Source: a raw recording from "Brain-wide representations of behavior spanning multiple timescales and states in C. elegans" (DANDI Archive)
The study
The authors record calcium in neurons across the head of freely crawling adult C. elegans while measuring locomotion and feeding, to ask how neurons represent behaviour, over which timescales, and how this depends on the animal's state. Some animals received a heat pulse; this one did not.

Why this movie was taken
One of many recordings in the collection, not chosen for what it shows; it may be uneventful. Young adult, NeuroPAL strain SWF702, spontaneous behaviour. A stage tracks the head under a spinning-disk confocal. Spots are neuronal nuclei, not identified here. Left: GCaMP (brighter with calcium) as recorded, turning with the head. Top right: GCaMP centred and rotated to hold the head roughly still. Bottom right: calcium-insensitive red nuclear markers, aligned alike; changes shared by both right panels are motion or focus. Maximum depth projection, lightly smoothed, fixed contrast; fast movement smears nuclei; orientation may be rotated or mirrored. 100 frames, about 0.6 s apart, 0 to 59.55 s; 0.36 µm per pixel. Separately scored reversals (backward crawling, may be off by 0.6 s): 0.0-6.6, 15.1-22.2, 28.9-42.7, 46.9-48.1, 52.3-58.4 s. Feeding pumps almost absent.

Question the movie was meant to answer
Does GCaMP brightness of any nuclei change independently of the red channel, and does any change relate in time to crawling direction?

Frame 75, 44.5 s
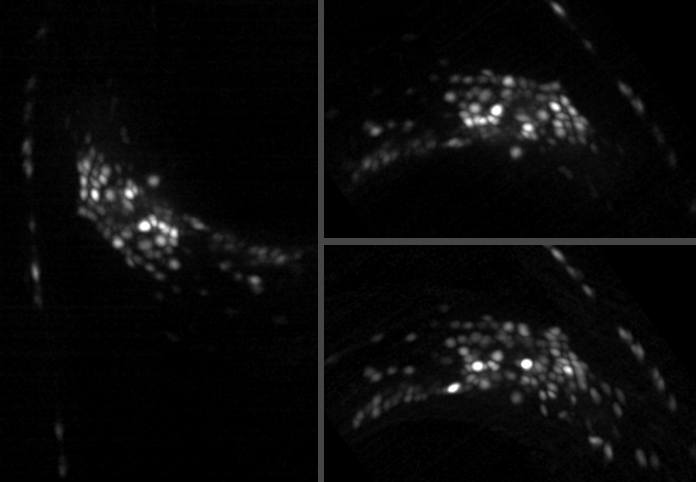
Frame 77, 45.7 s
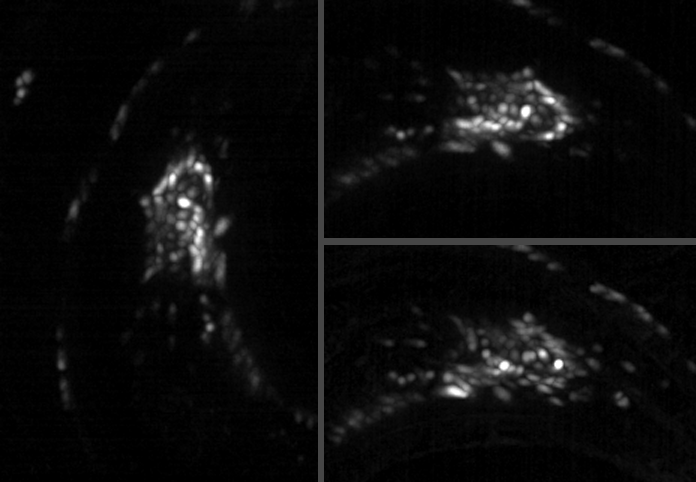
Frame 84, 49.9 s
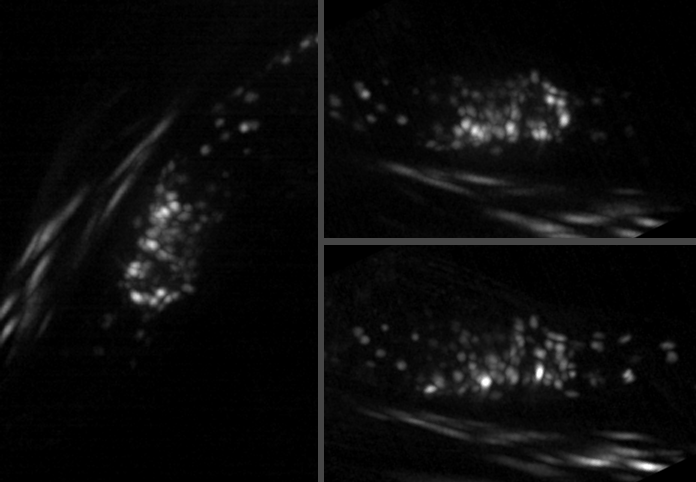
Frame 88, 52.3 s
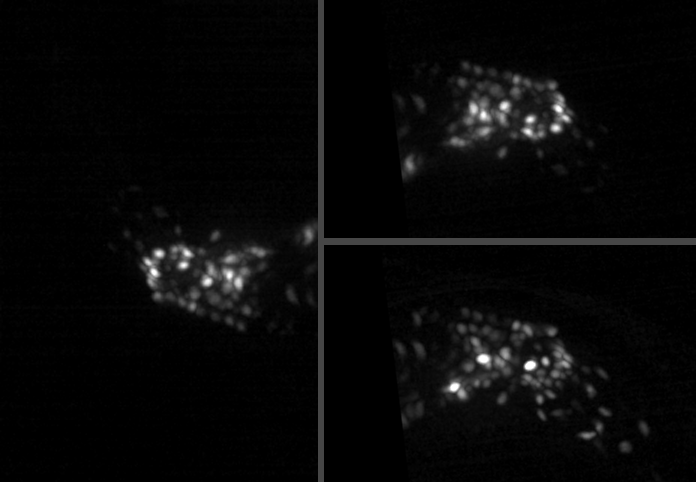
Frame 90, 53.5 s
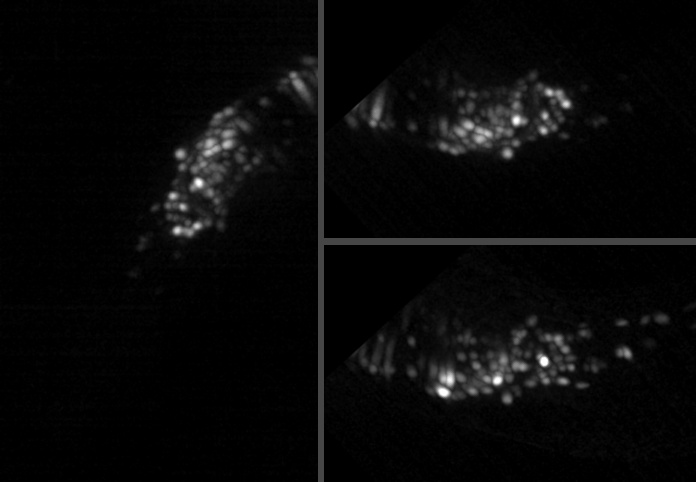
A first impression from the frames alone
A group of front-edge neurons switches to a shared high-calcium level for about 9 s. Seen in frames: these nuclei brighten by well over one and a half times at 43.9-44.5 s and form a bright ring or edge at 49.9-52.3 s, while red there stays nearly level. They return to their earlier level within about 3 s of the last reversal's start. Two earlier forward runs lack this rise. Inference: this is a temporary shared state or input, not a fixed part of forward crawling.

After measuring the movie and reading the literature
Front head neurons brighten when worm coils up
In one crawling worm, nerve cells at the front of the head became more active together for about 9 seconds as the worm coiled up, and a second coiling worm showed a weaker, briefly recorded rise; whether coiling or touching its own body causes this was not tested.

Several tests this claim needs could not be made. A depth projection cannot show whether the nose touched the body; no neuron was identified or tracked singly; rotation about the body axis was not measured; the source paper could not be opened. The link to coiling was noticed after the fact.

What is seen is one event in this animal. The front GCaMP/red ratio rose from 0.384 +/- 0.050 to 0.640, while the back fell slightly (0.77 to 0.69) and front red rose only 6%. The rise took about 1.2 s, lasted until 52.9 s, and fell within about 3 s of the last reversal's start. It settled about 20% above its earlier mean, so "returned to the earlier level" is only nearly true. The front region without its brightest spot also rose, 0.45 to 0.73, though three frames dipped into the earlier range and the spot itself had flared at 41.5-42.1 s. Bend-matched frames keep the difference (1.51-1.56 against 0.94-1.05), with one non-event frame at 1.68. Projection or roll could contribute, since each channel is projected separately and green scatters more, but near-level red argues against it as the whole cause.

The reader's "temporary state, not a fixed part of forward crawling" fits. What was missed is that the worm was coiling: its own body appears ahead of the nose at 43.9 s and is in view up to 49.9 s.

Of five other movies, one, rec_16049389, shows a visible coil, and it has a weaker rise: 1.40-1.53 times the median in four usable frames before the head leaves view. Without its brightest spot, the front ratio there rose from 0.28 to 0.41, but was 0.36 at 45.7 s, no higher than the 0.37-0.38 at 51.1-52.3 s. Three movies without a visible coil never exceeded 1.25; the fourth, rec_16049392, reached 1.67 as its clip ended, unresolved. So the count is two coiling animals of two with a rise, one of them partial, and one possible exception among four.

Self-contact is attractive because nose touch activates OLQ, CEP and RIH. But the second animal's spot rose before the body neared the nose, was also high (639) at 55.9 s, and front activity was near baseline at 51.1 s with the body still in view. A turn-motor state is equally plausible: RIV stays high about 10 s after ventral turns. I give contact 0.30, turn state 0.35, an unrelated state or cue 0.25 and optics 0.10.

The nearest papers opened are on applied nose touch, turns and coiled postures. What is left as new is a front-weighted group rise during a coil, cause unknown. The deciding test is to align labelled traces to every coil, with and without self-contact, at matched turn angle.

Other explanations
1) Motor or turn state of a deep coil, about 0.35. For: RIV stays high about 10 s into forward runs after ventral turns; the early rise of the spot in the second animal; fading near the next reversal's start (52.3 s; in the second animal at or before 50.5 s, unseen). Against: ends of earlier reversals at 6.6 and 22.2 s lack it; the bright nuclei form a ring ahead of the nerve ring, where most named turn cells are not thought to lie (general anatomy, not tested). 2) Self-contact input, about 0.30, evidence above. 3) A cue such as food or odour, or a spontaneous state unrelated to coiling, about 0.25. For: two events only; 59.6 s rise in rec_16049392 without a seen coil. Cannot be tested here. 4) Optical: rotation about the long axis, depth or overlap, about 0.10. For: the maximum projection picks the brightest depth separately in each channel, and red is scattered less than green, so rolling could change green more than red. Against: red front sum +6% versus green +72%, back ratio falling rather than rising, about 9 s duration, effect in all four bend bins. Bend matching tests in-plane bending, not roll. 5) Ordinary forward crawling: disfavoured; the two earlier forward runs have the lowest front values, and the rise persists through the 46.9-48.1 s reversal.

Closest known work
Nearest for the contact reading: PMC3145979 (opened, passages). Same: nose touch activates front mechanosensors OLQ and CEP, FLP and hub RIH, RIH up to 25 s. Differs: applied touch, identified cells, not coiling. Nearest for the motor reading: PMC11326294 (opened, passages), with journal version PMC13246447 (opened, passages). Same: activity lasting seconds around turns; RIV high about 10 s after ventral turns. Differs: head-steering cells; the passages I saw do not mention self-contact or a front-ganglion group. PMC5030097 (opened, passages): coil amplitudes peak near self-touch and the body may serve as a guide. Differs: posture only. Left as new: a front-weighted group calcium rise during a coil, in one animal with a partial repeat in a second, cells unidentified.

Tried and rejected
An automatic detector for a separate body loop failed, counting the animal's own cord in most frames, so coils were judged by eye in every second frame; a loop outside the field would be missed. One sheet script crashed and was rerun. The column kymograph was too coarse. Landmark anchoring slips in smeared or shifted frames (19.2, 45.1, 45.7 s). Values at 46.3-49.9 s in rec_16049389 were discarded because the head is out of view. The drops at heat pulses in a check were shared by front and back, so I no longer use them to validate the measure. My first version called roll excluded, called the back flat and gave coil 0.75 and contact 0.45; these are withdrawn. Cell identification was not possible. With the call limit nearly spent I ran no further test.

